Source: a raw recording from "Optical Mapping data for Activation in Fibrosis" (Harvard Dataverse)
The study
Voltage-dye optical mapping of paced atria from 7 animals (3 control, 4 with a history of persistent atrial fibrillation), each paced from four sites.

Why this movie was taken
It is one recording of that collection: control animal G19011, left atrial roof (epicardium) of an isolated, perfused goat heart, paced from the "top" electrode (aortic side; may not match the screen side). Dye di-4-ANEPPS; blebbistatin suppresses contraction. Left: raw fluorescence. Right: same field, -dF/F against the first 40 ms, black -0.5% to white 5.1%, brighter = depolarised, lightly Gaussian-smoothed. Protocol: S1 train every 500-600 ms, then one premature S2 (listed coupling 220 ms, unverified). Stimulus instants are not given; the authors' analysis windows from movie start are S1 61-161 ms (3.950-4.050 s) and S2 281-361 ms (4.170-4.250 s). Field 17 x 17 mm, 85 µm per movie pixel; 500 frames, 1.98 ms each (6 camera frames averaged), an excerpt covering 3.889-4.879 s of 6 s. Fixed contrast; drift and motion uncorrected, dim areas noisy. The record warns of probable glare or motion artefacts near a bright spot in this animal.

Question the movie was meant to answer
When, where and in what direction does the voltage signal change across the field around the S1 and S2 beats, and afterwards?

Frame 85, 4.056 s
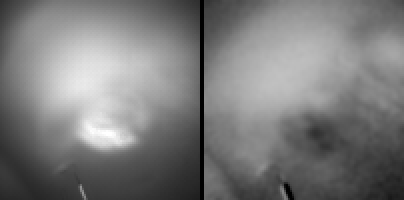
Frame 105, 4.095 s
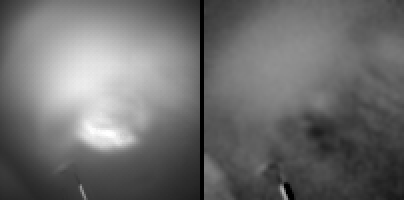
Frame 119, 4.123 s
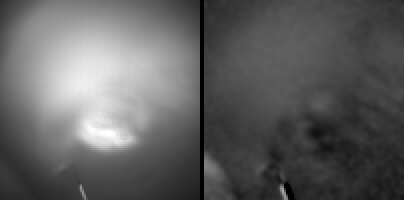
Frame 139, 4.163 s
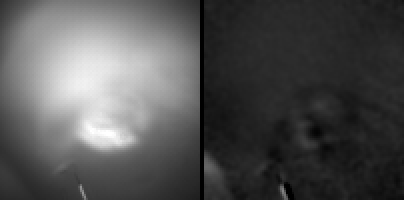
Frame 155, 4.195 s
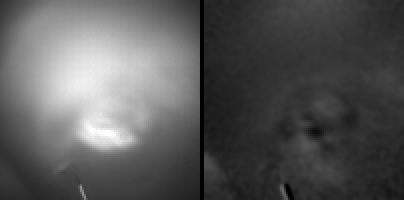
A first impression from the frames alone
A groove separates early from very late muscle, and the premature beat crosses to the late strip even later. Seen: the strip stays unexcited while the roof completes its upstroke, then rises sharply at 4.002-4.010 s and 4.217-4.226 s, about 17 ms after the band in S1 and 21 ms in S2. Wire-side muscle a few millimetres away has one of the earliest feet. Most of the roof keeps S1 timing in S2. Inference: the groove may be a fold, vessel, fat line or weakly coupled boundary that forces a detour or a slow crossing, with incomplete sodium-channel recovery adding the extra delay. A local line of delay in a control atrium would be a candidate site for block at shorter coupling. Motion is present here but fits poorly with such sharp, repeated rises. The added delay is only about two frames.

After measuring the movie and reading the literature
Corner strip fires late, later after premature beat
In one healthy goat atrium, a small strip beyond a dark groove at the edge of the picture fires about 17 ms after the main field on one regular beat and about 21 ms after it on the one early beat; why, and by what route it is reached, was not tested.

The deciding tests could not be run: pacing this heart from its other sites, placing an electrode on the strip, and sectioning the groove. What follows rests on one animal, one regular beat and one premature beat.

What is seen is solid. A small corner of this control atrium lies beyond a dark groove in raw fluorescence, and the activation map changes abruptly along the same line. When the regular beat sweeps the roof, the corner shows only a faint pedestal, best read as scattered light, then fires sharply 17.4 ms after the bright band and 15.1 ms after muscle just across the groove. After the premature beat the lags are 20.7 and 17.5 ms. The added 2.5-3.2 ms is little more than one frame. It survives noise resampling, 25 fit windows, steepest-rise timing and use of raw fluorescence alone. Of 180 strip pixels, 178 have a longer beat-to-beat interval than 107.6 frames. None of 250 patches outside the strip reaches the strip's value, although two dim lower-right patches come close.

It is not motion: displacement at the groove is at most about 0.12 pixel and has faded by the time the strip fires. Simulated frame averaging and temporal smoothing do not shift the timing. One detail of the first reading needs softening: the early wire-side muscle is about 6 mm away and the right edge is earlier still.

The cause is inferred. In the regular beat the strip fires almost all at once, with no wave seen spreading from the groove. That leans towards a separate fold or neighbouring structure fed by a longer route outside or below the field. But the strip is only 2-3 mm wide, so slow crossing followed by fast spread remains possible, and in the premature beat there is a shallow gradient. Incomplete recovery is compatible with the strip's raised level before the premature beat, but slower upstroke could not be established: its uncertainty overlaps the adjacent roof and the fit was unstable.

None of five other animals has a sharp late region in both beats at one place. The same detector did find a premature-only step clearly visible by eye in a persistent-AF animal. Framing differs between hearts, so this absence says little.

The nearest paper, the inferred source, reports pooled slow-conduction area with no significant premature increase in controls, and its text read here mentions no such strip; its figures were not viewable. Delay and block that grow with prematurity are well known. What remains is a real, probably anatomical, single example of a known kind.

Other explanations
(1) Slow conduction across the groove through weak coupling, about 25%: for, 15 ms over roughly 0.5 mm and a larger lag in S2; against, near-simultaneous firing of the far side in S1 without an entry point, which does not exclude it. (2) Local incomplete recovery as the whole cause of the extra S2 delay, about 10%: for, raised pre-S2 level; against, upstroke slowing is not established (width ratio range 1.06-1.92 overlaps adjacent roof 0.98-1.35, a check, and the ratio was unstable across fit windows); it cannot explain the S1 lag. (3) Motion, glare or shadow edge, under 5%: for, the record warns of artefact in this animal and the strip's S1 recovery phase is uneven; against, the bright spot is elsewhere, displacement at the groove is at most about 0.12 pixel and mistimed, and raw fluorescence gives the same timing. (4) Ventricle across the AV groove, under 5%: 17 ms is too short for AV conduction (established knowledge). The probabilities are judgements.

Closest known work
Nearest: PMC8496790 (opened), same dataset by inference: slow regions stay in place and enlarge with S2 in persistent-AF goats. Differs: pooled area, no significant premature change in controls, no strip described. PMC9390318 (opened): human right atrium; block defined as 12 ms or more between electrodes, increasing with programmed extrasystoles. Same: a step of this size is called block and prematurity worsens it. Differs: species, chamber, electrodes. PMC7074567 (opened, passages): conduction delay and block increase in spontaneous extrasystoles. PMC4400155 (opened, passages): optical upstrokes mix depth and lateral scattering, in rabbit ventricle; a caution for the groove's two-step signal. PMC7733572 (search abstract only): rate-dependent block at a pulmonary vein junction after ablation. Left as new: only the description of this one strip in one control animal.

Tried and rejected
Motion as cause: rejected. Scatter alone: rejected; it explains only a pedestal of about 0.14 of the adjacent roof signal. Frame averaging and temporal smoothing: simulated 6-sample averaging with 1.4 ms smoothing, ten sampling phases and a raised S2 baseline shifted the fitted time by under 0.01 ms; noise, spatial smoothing and a drifting baseline were not simulated, but the raw panel agrees. Spatial smoothing could blur the groove, not create a late strip many pixels wide. Excerpting leaves one beat of each kind, so beat-to-beat variability is unknown. Dropped: S2 upstroke slowing in the strip (unstable fit), propagation speed inside the strip (15 m/s and 1.8 m/s mean near-synchrony only), strip repolarisation timing (sub-regions differ, frames 115-131 in S1). Scripts in checks failed or stopped and were redone in checks.

